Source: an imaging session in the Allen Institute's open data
# Busy between trials: motor cortex around a neuron that earns water

A mouse was rewarded for firing one neuron in its motor cortex, and it succeeded on 76 of 77 trials. Yet none of the other recorded cells built up towards that neuron's winning bursts. Many were busy at other times. Several fired during drinking, and one fired when the tongue stopped. Four that were almost silent at rest became strongly active between trials, while the empty water port still sat in front of the mouth.

Activity before a trial is usually read as preparation. In these four cells it faded after the port left and did not predict how fast the next trial would go. Its cause is open, because it followed both a drink and a pulse of blue light, although light outside the task did not evoke it. Meanwhile, the cells that had been most active at rest fell largely quiet when the task began. Three of them switched back on halfway through, around the time of the only failure.

## The circuit and the experiment

Layer 2/3 of motor cortex combines sensory, thalamic and local input and passes the result to the output neurons of layer 5. A brain-computer interface gives this circuit an unusually clear job, because the experimenter decides which cell matters. In the published version of this task, mice raised the activity of that "conditioned" cell within minutes while most other cells changed little (Daie and colleagues, 2026, preprint, PMC12991118).

This session imaged primary motor cortex 125 micrometres deep, in the upper part of layer 2/3, in an eight-month-old male mouse. Its excitatory neurons carried the calcium indicator GCaMP6s, which brightens with firing and fades over about a second. The experimenter picked 25 sites. Two appear to share one source, leaving 24 presumed cells. Activity is given as percentage brightening above each cell's baseline.

Each trial began with the water port withdrawing and a tone sounding 0.18 seconds later. Whenever the conditioned cell's brightness exceeded a fixed threshold, the port stepped towards the mouse, faster the brighter the cell. If it travelled six millimetres within ten seconds, a lick released water. The port then stayed in place until the next trial, typically about six seconds later. A new trial could start only once the conditioned cell was quiet.

The session had one unusual feature. About 2.3 seconds after each reward, and also after the miss, the rig delivered blue light for 1.0 to 3.7 seconds. No trial went without it. The next tone usually came 2.2 seconds after the light ended. Imaging was blind during the light, and the records do not say whether the mouse carried a light-sensitive protein. The 14-minute task was preceded by three minutes of rest and then by a short block with no trials. That block contained eight blind periods with the same signature, which I take to be the light given alone.

## 1. Starting the task changes which cells are active

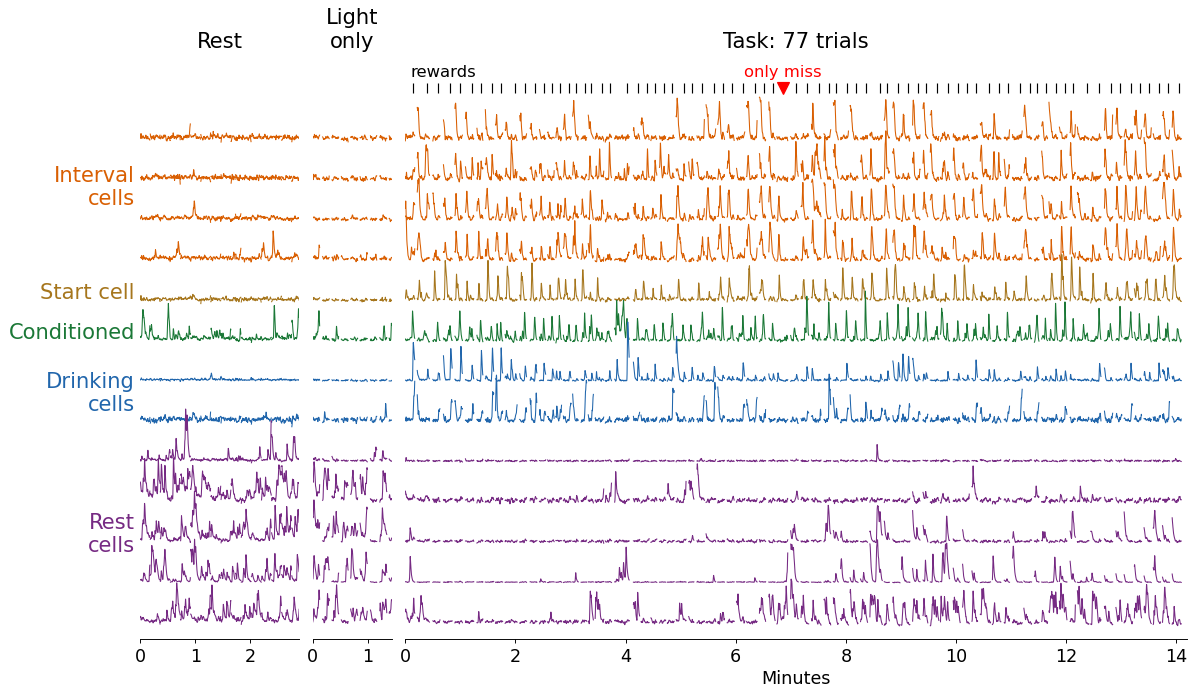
The figure shows 13 of the cells, each scaled to its own range, with gaps where imaging was blind. The group names describe when the cells fired and do not imply distinct cell types.

Seven "rest cells" were active, meaning more than 75% above baseline, for an average of 40% of the rest period. In the light-only block they were active 38% of the time, so their liveliness was no fluke of the period used to pick them. During the first 30 trials this fell to 6%. One cell went from 52% at rest to under 1%.

Other cells did the reverse. Four "interval cells", a "start cell" and the strongest "drinking cell" were each active for between 0 and 6% of the rest period, and for 14 to 25% of the first 30 trials. Their activity was organised by the trial cycle. Altogether, 14 of the 24 cells were raised in at least one phase of the trial, exceeding time-shifted controls by more than four standard deviations, and about ten rose by more than 25 percentage points. Because the cells were hand-picked, these proportions are not a census of the layer.

A change in focus or overall brightness cannot easily make some cells silent and others active within the same minute. A change of behavioural state can. In layer 5 of mouse motor cortex, movement suppresses some neurons by damping their voltage fluctuations and excites others through added drive that depends on noradrenaline (Schiemann and colleagues, 2015, PMC4451462). Something similar may happen here, although that study found no change in average firing in its small layer 2/3 sample. An average could easily hide an exchange like this one.

## 2. Four cells fire in the wait before the next trial

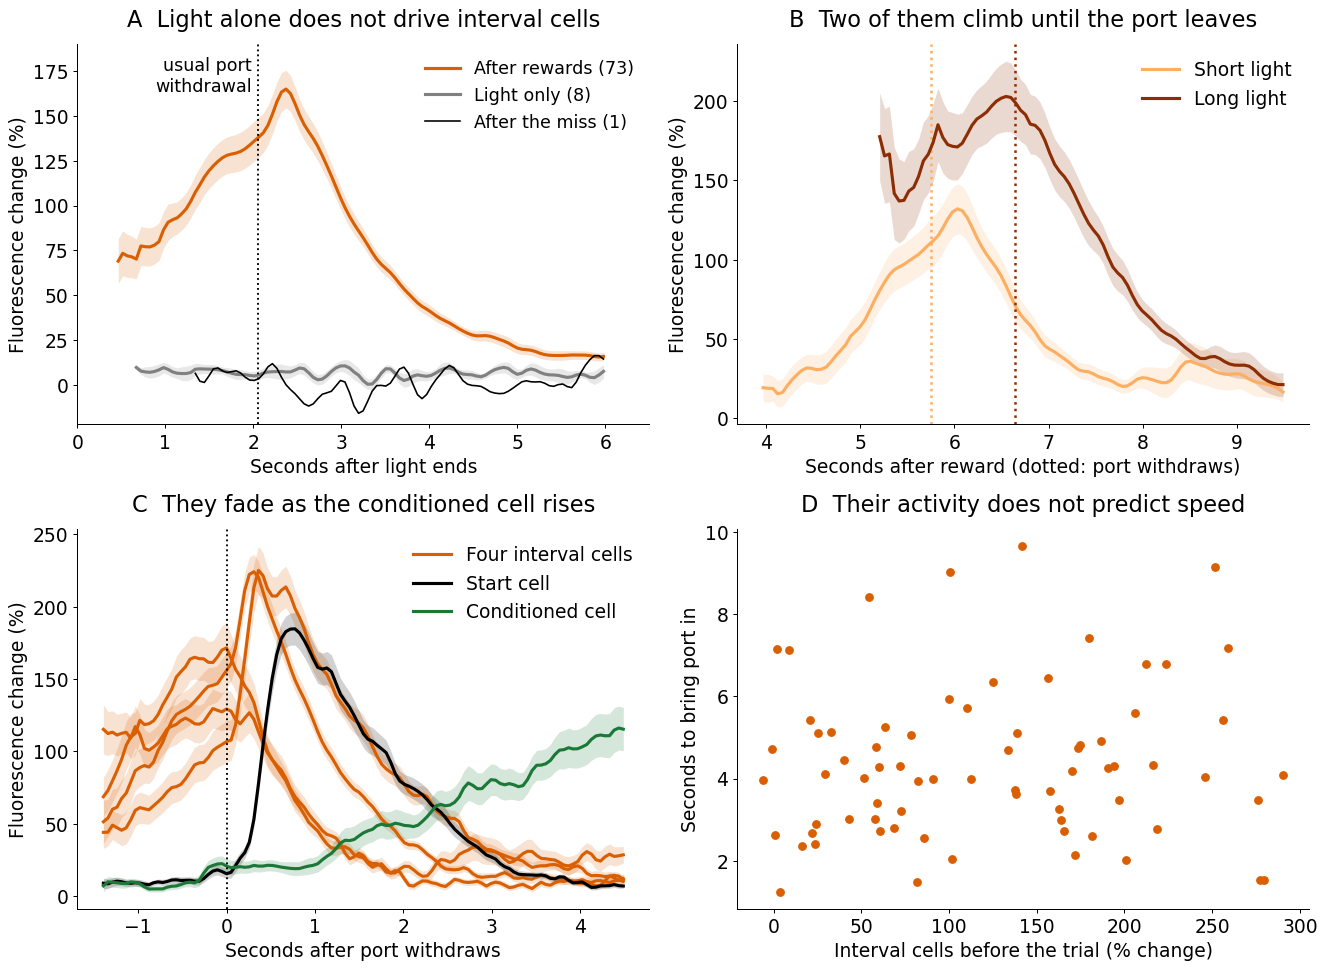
In the last second before the port withdrew, the four interval cells averaged 121% above baseline across 73 ordinary intervals. They tended to be strong or weak together, with correlations between cells of 0.34 to 0.71, which suggests a shared input. Their activity was already large after the very first reward, so it did not have to be learned that day. Imaging saw only the last 1.5 seconds of a typical wait.

The obvious suspect is the blue light, since neurons can rebound after being inhibited. But at the same delay after light given alone, these cells averaged only 7% (panel A). In 66 of the 73 task intervals they exceeded the largest of the eight light-only values. After the single miss, when light came without water and the port was out of reach, they reached 6%. That one trial is weak evidence, since five rewarded intervals were as quiet.

Three of the four cells clearly climbed through the interval. Two reached higher levels after longer light, which also meant a longer wait (panel B; rank correlations 0.33 and 0.39). In these two, time since reward predicted activity on held-out trials about twice as well as time since the light ended: 17% and 21% of the variance, against 8% and 10%. But the light always began at the same delay after reward, so either could have started the climb, and a rebound could also grow with longer light. Light is not enough to drive the group outside the task, but it may still shape or trigger their activity within it.

The climb ended when the port left (panel C). Two cells began to fade at about that moment. The other two gave a final surge, peaking 0.3 to 0.4 seconds after withdrawal. The start cell, quiet throughout the wait, came last and peaked at about 0.8 seconds. This order held in both odd and even trials. The start cell responded on 64 of 73 trials. It was silent after the miss, when the port had only a short way to retreat, but responded weakly on the first trial, when the port was not at the mouth either. Its trigger could be the port, the tone or the mouse's reaction to them.

My guess is that the interval cells reflect a movement, such as resettling the paws or exploring the port. They do not all need a reward: one gave its largest signal of the session as the first trial opened, before any water had been earned. The nearness of the port alone is also a poor explanation. Three of the four stayed close to baseline when the port had advanced most of the way during a trial, although the fourth sometimes fired then. An internal expectation of the next trial remains possible.

## 3. The interval activity does not predict the next trial's speed

Across many sessions of this task, stronger activity before a trial went with shorter trials and grew with learning. The cells carrying it also showed the largest changes in connectivity (Daie and colleagues). The four cells here fire at the right time to belong to that population, but they showed neither the link to speed nor the growth.

Their activity ranged from nothing to nearly 300% above baseline, and its rank correlation with the time needed to bring the port in was 0.08 (panel D; 95% interval −0.17 to 0.33). Trials after the weakest third of intervals took a median of 4.0 seconds, and those after the strongest third took 4.3 seconds. Using all 24 cells predicted held-out trial times no better than guessing the average. The group's activity did not grow reliably over the session either (correlation 0.11). The length of the light was also unrelated to the speed of the following trial (−0.02).

Four cells cannot overturn a result drawn from hundreds per session. They do show that a cell can fire strongly before a trial without setting that trial's pace. The timing offers a possible reason: these cells had largely faded two to three seconds into the trial, before the typical winning burst began.

## 4. The conditioned cell fires late and abruptly

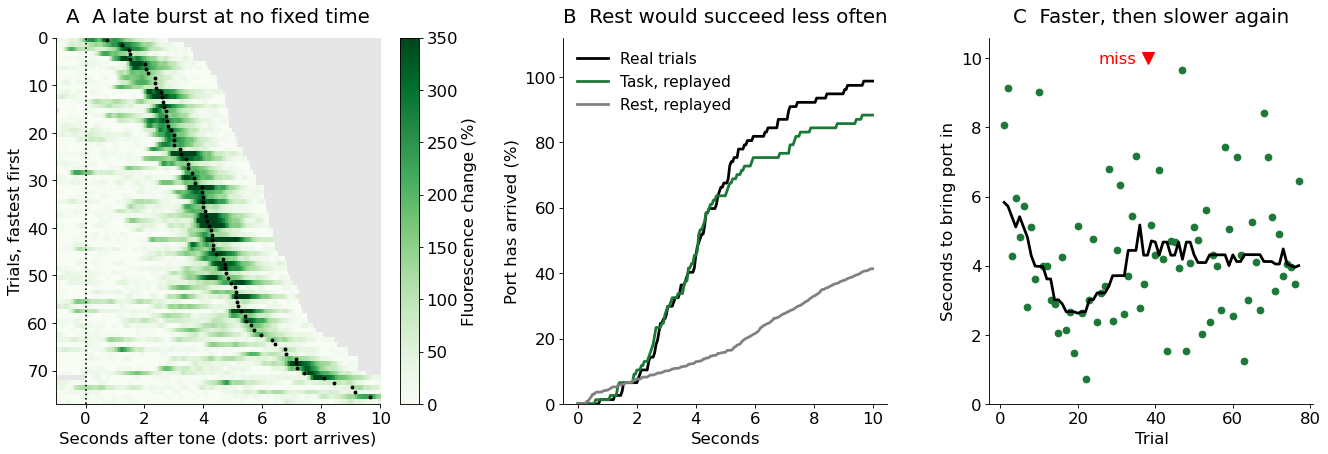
The tone did not trigger the conditioned cell directly. The cell was above threshold for only 11% of the first second after the tone, about as often as in the light-only block (12%), though the rule for starting a trial favours quiet at that moment. In trials still under way, the figure then rose to 19% in the next second, 25% in the third and 44% in the fourth.

The winning burst began a median of 3.3 seconds after the tone, with the middle half of trials spanning 2.1 to 4.8 seconds (panel A). It typically peaked about 290% above baseline and brought the port home 0.7 seconds after it began. On a typical trial, 78% of the port's steps came in the final second. The smooth rise in the cell's average trace is thus largely made of abrupt events at scattered times.

These bursts were more than the cell's resting habit. A simulated port, tuned to match the real arrival times, arrived on 88% of trials when fed the cell's task activity. Fed its resting activity, it arrived in only 41% of ten-second stretches (panel B). The real mouse reached the port within 4.1 seconds on half its trials, which resting activity managed 13% of the time. The comparison flatters rest, when the whole field was about 12% brighter: with the cell's baseline matched, the 41% falls to about 25%.

No other recorded cell announced the burst. In the 0.7 seconds before onset, none was reliably more active than at the same point in trials whose burst came later. Most were slightly dimmer, one interval cell by about 20 percentage points. One cell joined the burst strongly, but on only six trials. A general surge of local activity, or a glow from the surrounding tissue, therefore cannot explain the bursts.

A plausible mechanism is that the circuit becomes permissive a few seconds into the trial, and a brief input from outside this sample then sets off the cell. That input could accompany a body movement. Nothing here shows that the mouse controlled the cell without moving.

## 5. Speed improves within minutes, then slips

The mouse succeeded on all of its first 37 trials, so any learning had to appear as speed. The median time to bring in the port fell from 5.4 seconds in the first ten trials to 3.0 seconds in trials 11 to 30. It then went back up to 4.3 seconds for the remainder (panel C). The threshold and the port's step size never changed. I chose these divisions after seeing the data, and allowing for that, chance gives so strong a pattern about 4% of the time. Across the whole session there was no steady trend (correlation 0.04).

The slowing did not come from a weakening cell or from the field's gradual 10% dimming. The cell's median burst was 234% in the first stretch, 287% in the second and 325% in the last, although that rise was not statistically reliable. Late in the session the bursts were at least as large and simply came later.

The early gain resembles the rapid learning reported for this task. The later loss may reflect weak incentive: when almost every attempt pays within the time limit, hurrying gains little. Warming up followed by fading thirst could produce the same curve with no change in synapses, and the repeated light could also have contributed.

## 6. Drinking has its own sequence, ending with a cell that marks the last lick

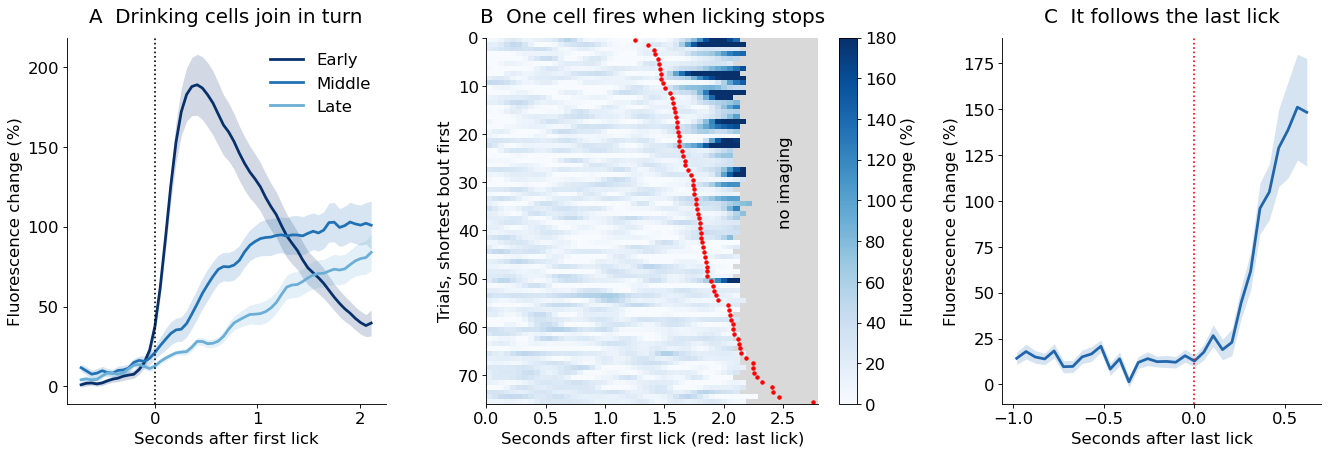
The mouse was ready for the port. Its first lick landed a median of 0.08 seconds after the port arrived. It then licked about ten times a second, slowing to six by the end of the bout. Three cells joined in turn, reaching half their peak 0.15, 0.46 and 0.93 seconds after the first lick (panel A). The order was the same in odd and even trials. The later two were intermittent and had not begun to fall when the light cut off imaging, so the sequence describes the visible part of an average bout.

A fourth cell stayed quiet throughout licking and fired when it ended, in 20 of the 28 bouts short enough to give a clear view (panels B and C). Its signal began to rise about 0.25 seconds after the last lick and reached about 150% by 0.6 seconds. Time since the last lick explained 46% of its variance on held-out trials, whereas time since reward explained 16%. Shorter bouts brought more activity at a fixed time after reward, even allowing for the passage of the session (correlation −0.57). All of this came before the blue light.

Because this cell follows the last lick, it is unlikely to be the command to stop. Some cerebellar Purkinje cells, by contrast, ramp up before a licking bout ends (Gaffield and colleagues, 2022, PMC9075950). The cortical cell more probably reports the stop or takes part in the next act, such as closing the mouth or swallowing. Daie and colleagues also saw population activity tied to the end of drinking. This cell shows how sharp that signal can be in a single neuron.

## 7. Halfway through, part of the resting pattern returns

Three rest cells came back, as the bottom three traces of the first figure show. Their activity stepped up at about trials 36, 39 and 43, each step larger than in any of 500 shuffles of trial order. Between the first 30 trials and the trials after the miss, their active time rose from 10% to 46%, from 1% to 16% and from 7% to 29%. The other four rest cells did not clearly recover, and the interval cells carried on as before. The circuit ended the session in a mixture of its resting and working patterns.

The only miss was trial 38, and it is tempting to blame it. But one cell had already switched on two trials earlier, and two had flickered on around trial 20. The miss may as easily be a symptom of the change as its cause. Drifting focus is an unlikely explanation. Depth dipped slightly in mid-session, and one of the three cells partly tracked it, but depth later recovered while the cells stayed active.

Other signs would fit waning thirst or arousal. Licking bouts shortened from 2.2 seconds in the first ten trials to 1.6 seconds in the last 27, while the average rhythm stayed near 7.5 licks per second. Over the same span the earliest drinking cell's response shrank from 425% to 92%, with most of the fall coming before trial 30. Against a simple account, the three returning cells did not predict which individual trials would be slow. They seem to mark a slow change in state that left the conditioned cell able to do its job.

## What this session can and cannot say

These are 24 selected cells in one mouse on one day. Their signals include some light from surrounding tissue, and about a quarter of the task was lost to the blue light and its aftermath. Brain motion, sampled only about once a second, accounted for at most 10% of the variance in the interval cells but about 20% in the rest cell that tracked depth. Licking was the only body movement available, and the cells' positions were not, so neither posture nor distance between cells could be tested.

Within those limits, this patch of cortex covered the whole cycle of earning, drinking, stopping and waiting, with largely different cells for each part. Only one part earned water. The other cells' firing followed the phase of the trial and probably the animal's overall state, and it revealed little about when the next winning burst would come.

